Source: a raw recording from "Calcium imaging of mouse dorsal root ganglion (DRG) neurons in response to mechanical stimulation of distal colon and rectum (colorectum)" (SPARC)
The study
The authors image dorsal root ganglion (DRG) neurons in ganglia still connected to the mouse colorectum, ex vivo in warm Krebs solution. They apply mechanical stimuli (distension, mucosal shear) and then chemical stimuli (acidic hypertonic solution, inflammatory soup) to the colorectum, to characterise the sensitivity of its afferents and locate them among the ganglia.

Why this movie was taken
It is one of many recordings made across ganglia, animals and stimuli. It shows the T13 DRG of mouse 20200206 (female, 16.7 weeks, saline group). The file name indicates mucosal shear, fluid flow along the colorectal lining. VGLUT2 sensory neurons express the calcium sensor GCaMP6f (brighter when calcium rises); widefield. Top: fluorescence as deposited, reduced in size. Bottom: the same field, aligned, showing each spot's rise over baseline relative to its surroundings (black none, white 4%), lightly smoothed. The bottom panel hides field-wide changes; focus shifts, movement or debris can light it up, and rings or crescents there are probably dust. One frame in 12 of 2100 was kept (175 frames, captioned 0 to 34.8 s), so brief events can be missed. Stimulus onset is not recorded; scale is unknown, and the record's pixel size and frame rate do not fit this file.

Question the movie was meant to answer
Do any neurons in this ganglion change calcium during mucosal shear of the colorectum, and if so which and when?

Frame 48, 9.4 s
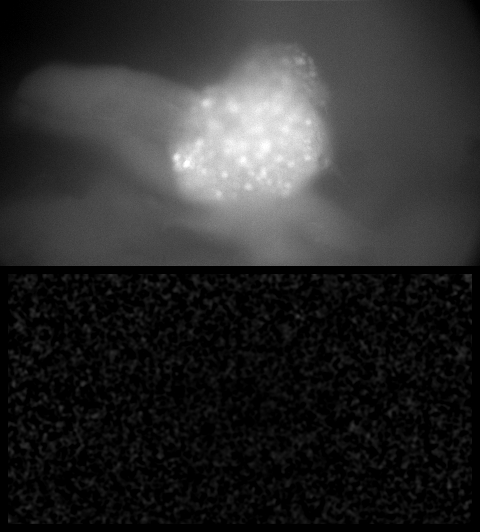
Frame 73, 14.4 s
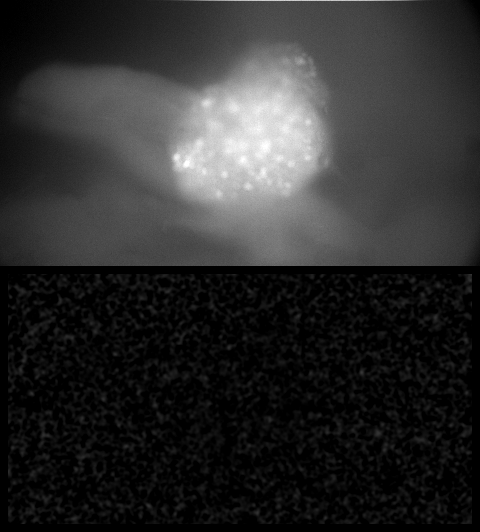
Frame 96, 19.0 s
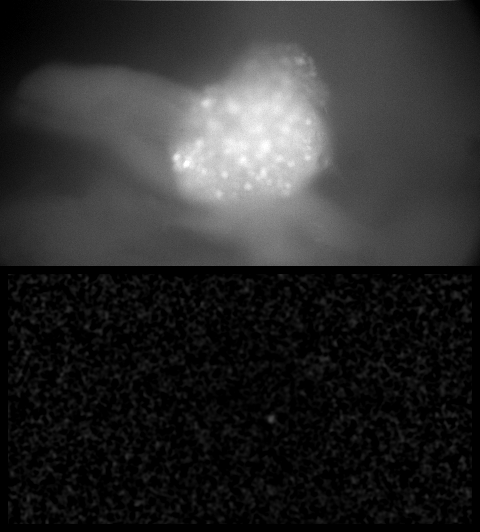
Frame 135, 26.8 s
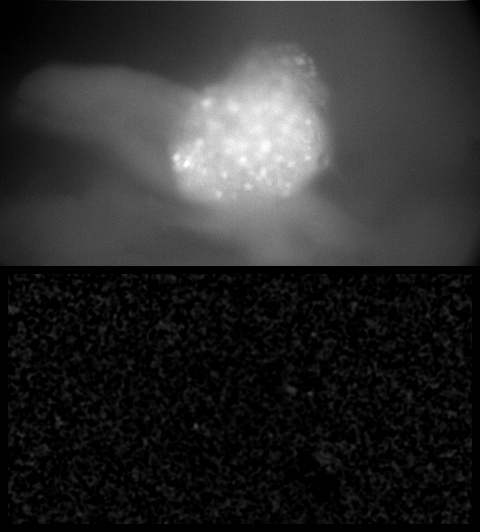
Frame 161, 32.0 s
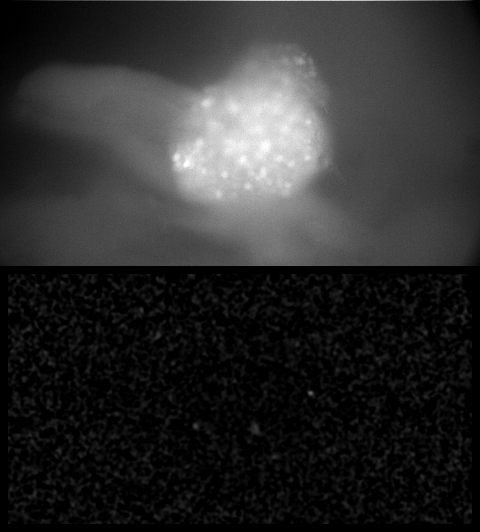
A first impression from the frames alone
One neuron stays active for about 14 s in waves roughly 5 s apart, then falls silent. Seen: the kymograph shows one fixed streak that starts abruptly near 12.8 s, stays weak, strengthens at about 16 to 20 s, dips near 21 s, returns at about 22 to 24 s and ends by about 27 s. The main peaks (about 13.0, 17.8 and 23.0 s) are about 5 s apart, with a shoulder near 19.6 s. Known: GCaMP6f falls within 1 to 2 s of a short burst, and mucosal afferents usually answer briefly, so the activity must be renewed repeatedly. Inference: a slow drive, such as colorectal contractions pulling on a stretch-sensitive ending, or intrinsic bursting in the soma, could pace it. Three unequal peaks do not establish a rhythm, and the captioned times are uncertain.

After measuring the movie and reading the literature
One sensory neuron's 13-second uneven activity, not rhythm
In one recording named for fluid flow through a mouse's lower gut, one nerve cell in a connected sensory ganglion was active for about 13 seconds in two clear humps, but nothing shows a regular beat or that the gut caused it.

What caused this activity cannot be tested here: no stimulus times, gut pressure, nerve block or full-rate frames. What follows concerns 1 cell and 1 bout, in 1 of 4 movies of this ganglion.

The bout is real. In raw aligned fluorescence a small, dim cell between bright neighbours rises 2.5% over its surroundings at about 17.8 s; the largest of 381 other spots reaches 0.49%. Its ring stays flat, the tissue moves less than a quarter of a pixel and nothing is clipped. Debris shadows cross the ganglion only from about 23.8 s, affecting the tail at most. Frame-skipping and downsizing cannot create a 13-s rise, though they hide single spikes.

The rhythm is not established. Of three claimed peaks, two are resolved, at 17.8 and 23.0 s. A single hump plus real noise from 306 spots mimics this in 1 of 306 cases; yet 10 of 306 other spots show a comparable peak somewhere in 12-28 s, 3 before debris arrives, so the second hump is likely rather than certain. The first 'peak' is a step with no measurable dip after it, and the 19.6 s shoulder is within error. One 5.2 s interval remains, and randomly timed events with this cell's decay give 4.5-5.6 s in 13-26% of simulated runs.

That firing was renewed is a sound inference. The same spot is bright at the first frame of the distension movie at this focal plane and decays with a time constant of 1.0 s, near the 1-2 s the laboratory reports.

That decay also cuts against a simple response to flow: the cell had been active just before another run, more than any of 306 other spots in that first second, and then did not rise during distension. It may be a mucosal-type afferent answering flow, since it was quiet for 12 s and a neuron in the other shear movie starts at 12.0 s; but other shear-movie onsets scatter from 13.8 to 31.6 s. Flow-driven and ongoing activity are about equally likely (0.45 each). For comparison, some distension-driven neurons here and in another mouse give flat plateaus, so stimulus-locked responses are visible by this method. The other two movies of this ganglion are at a different focal plane and settle nothing.

The nearest paper opened, PMC6513768, already describes shear responses as a few spikes over seconds that sum in GCaMP6f. A review says mucosal afferents are generally silent at rest and answer briefly; human rectal nerves fire irregularly with silent spells. What is left as new is one 13-s, two-hump trace in a cell of unproven class. It is an ordinary bout of irregular activity.

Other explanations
1) Contraction-paced or intrinsic ~5 s bursting: about 0.07. For: one 5.2 s interval; cell 127,310 has local peaks at 24.4, 29.4, 34.2 s, but the first is under debris and the other prominences (0.56, 0.38) are near or below the null 95th percentile 0.53. Against: random events filtered with tau 0.98 s give two or more humps in 62-94% and a 4.5-5.6 s interval in 13-26% of 2,000 runs per setting (ad hoc). No 0.2 Hz peak in this movie's brightness or sharpness.
2) One smooth irregular plateau whose second hump is noise: about 0.05. For: 3 of 306 spots show such a peak before debris. Against: 1 of 306 in the one-hump test.
3) Valve-driven pulses: about 0.05. Distension plateaus in lyr1_2 (about 19-23, 25-30 s) and T12 (about 17.5-22, 24-28.5 s) are about 6.5 s apart and flat-topped; this cell's humps are not.
4) Debris, focus or motion: below 0.05 for the humps; may shape the tail after 24 s.
5) Two overlapping cells taking turns: about 0.05; centroid fixed within 0.5 px.
6) Non-neuronal cell: unlikely given VGLUT2-Cre and about 1 s decay (inference).

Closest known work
NEAREST: PMC6513768 (opened). Same laboratory, same kind of preparation; Fig 3C caption shows a typical GCaMP6f response to luminal shear; a few spikes over seconds, summation above 0.5 Hz. Same: seconds-long signal built from renewed spikes. Differs: L5-S1 ganglia, pelvic path. Left as new: only a 13-s two-hump trace in one T13 cell of unproven class.
PMC7991386 (opened): as above, includes T13.
PMC3791392 (opened): stretch causes maintained calcium transients in mouse rectal afferent endings, persisting in nifedipine. Differs: endings, stretch.
PMC6288476 (opened), review: mucosal afferents generally silent at rest, brief bursts to stroking; muscular afferents respond to contraction.
PMC5298880 (opened): human rectal nerves ex vivo fire irregularly with quiet spells up to 30 s. Differs: human, nerve trunks.
PMC11017743 (opened in part): spontaneous calcium transients in mouse L4 DRG in inflammation. Differs: in vivo, somatic, GCaMP6s.
PMC5739434 (not opened, abstract): rat bladder afferent firing related to transient contractions.

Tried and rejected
Motion, focus, clipping and debris as source of the humps: rejected, except the tail. Field-wide 0.2 Hz oscillation: none in this movie; lyr1_3 brightness and lyr2_2 sharpness had about 5 times median power at 0.2 Hz, not followed up. Simultaneous two-plane capture of lyr1_3 and lyr2_3: brightness residuals correlate only 0.09 and active cells differ, so treated as separate runs; not proved. Shared 5-s timing across other active cells: none consistent. My first report's statement that 5 of 5 movies show multi-second activity is dropped: it mixed in stimulus-evoked distension responses. Its choice of dip and peak windows from the same trace was replaced by a check. Full-rate frames unavailable. Searches for contraction-paced colonic afferents and bursting DRG somata found no match for slow 5-s waves.

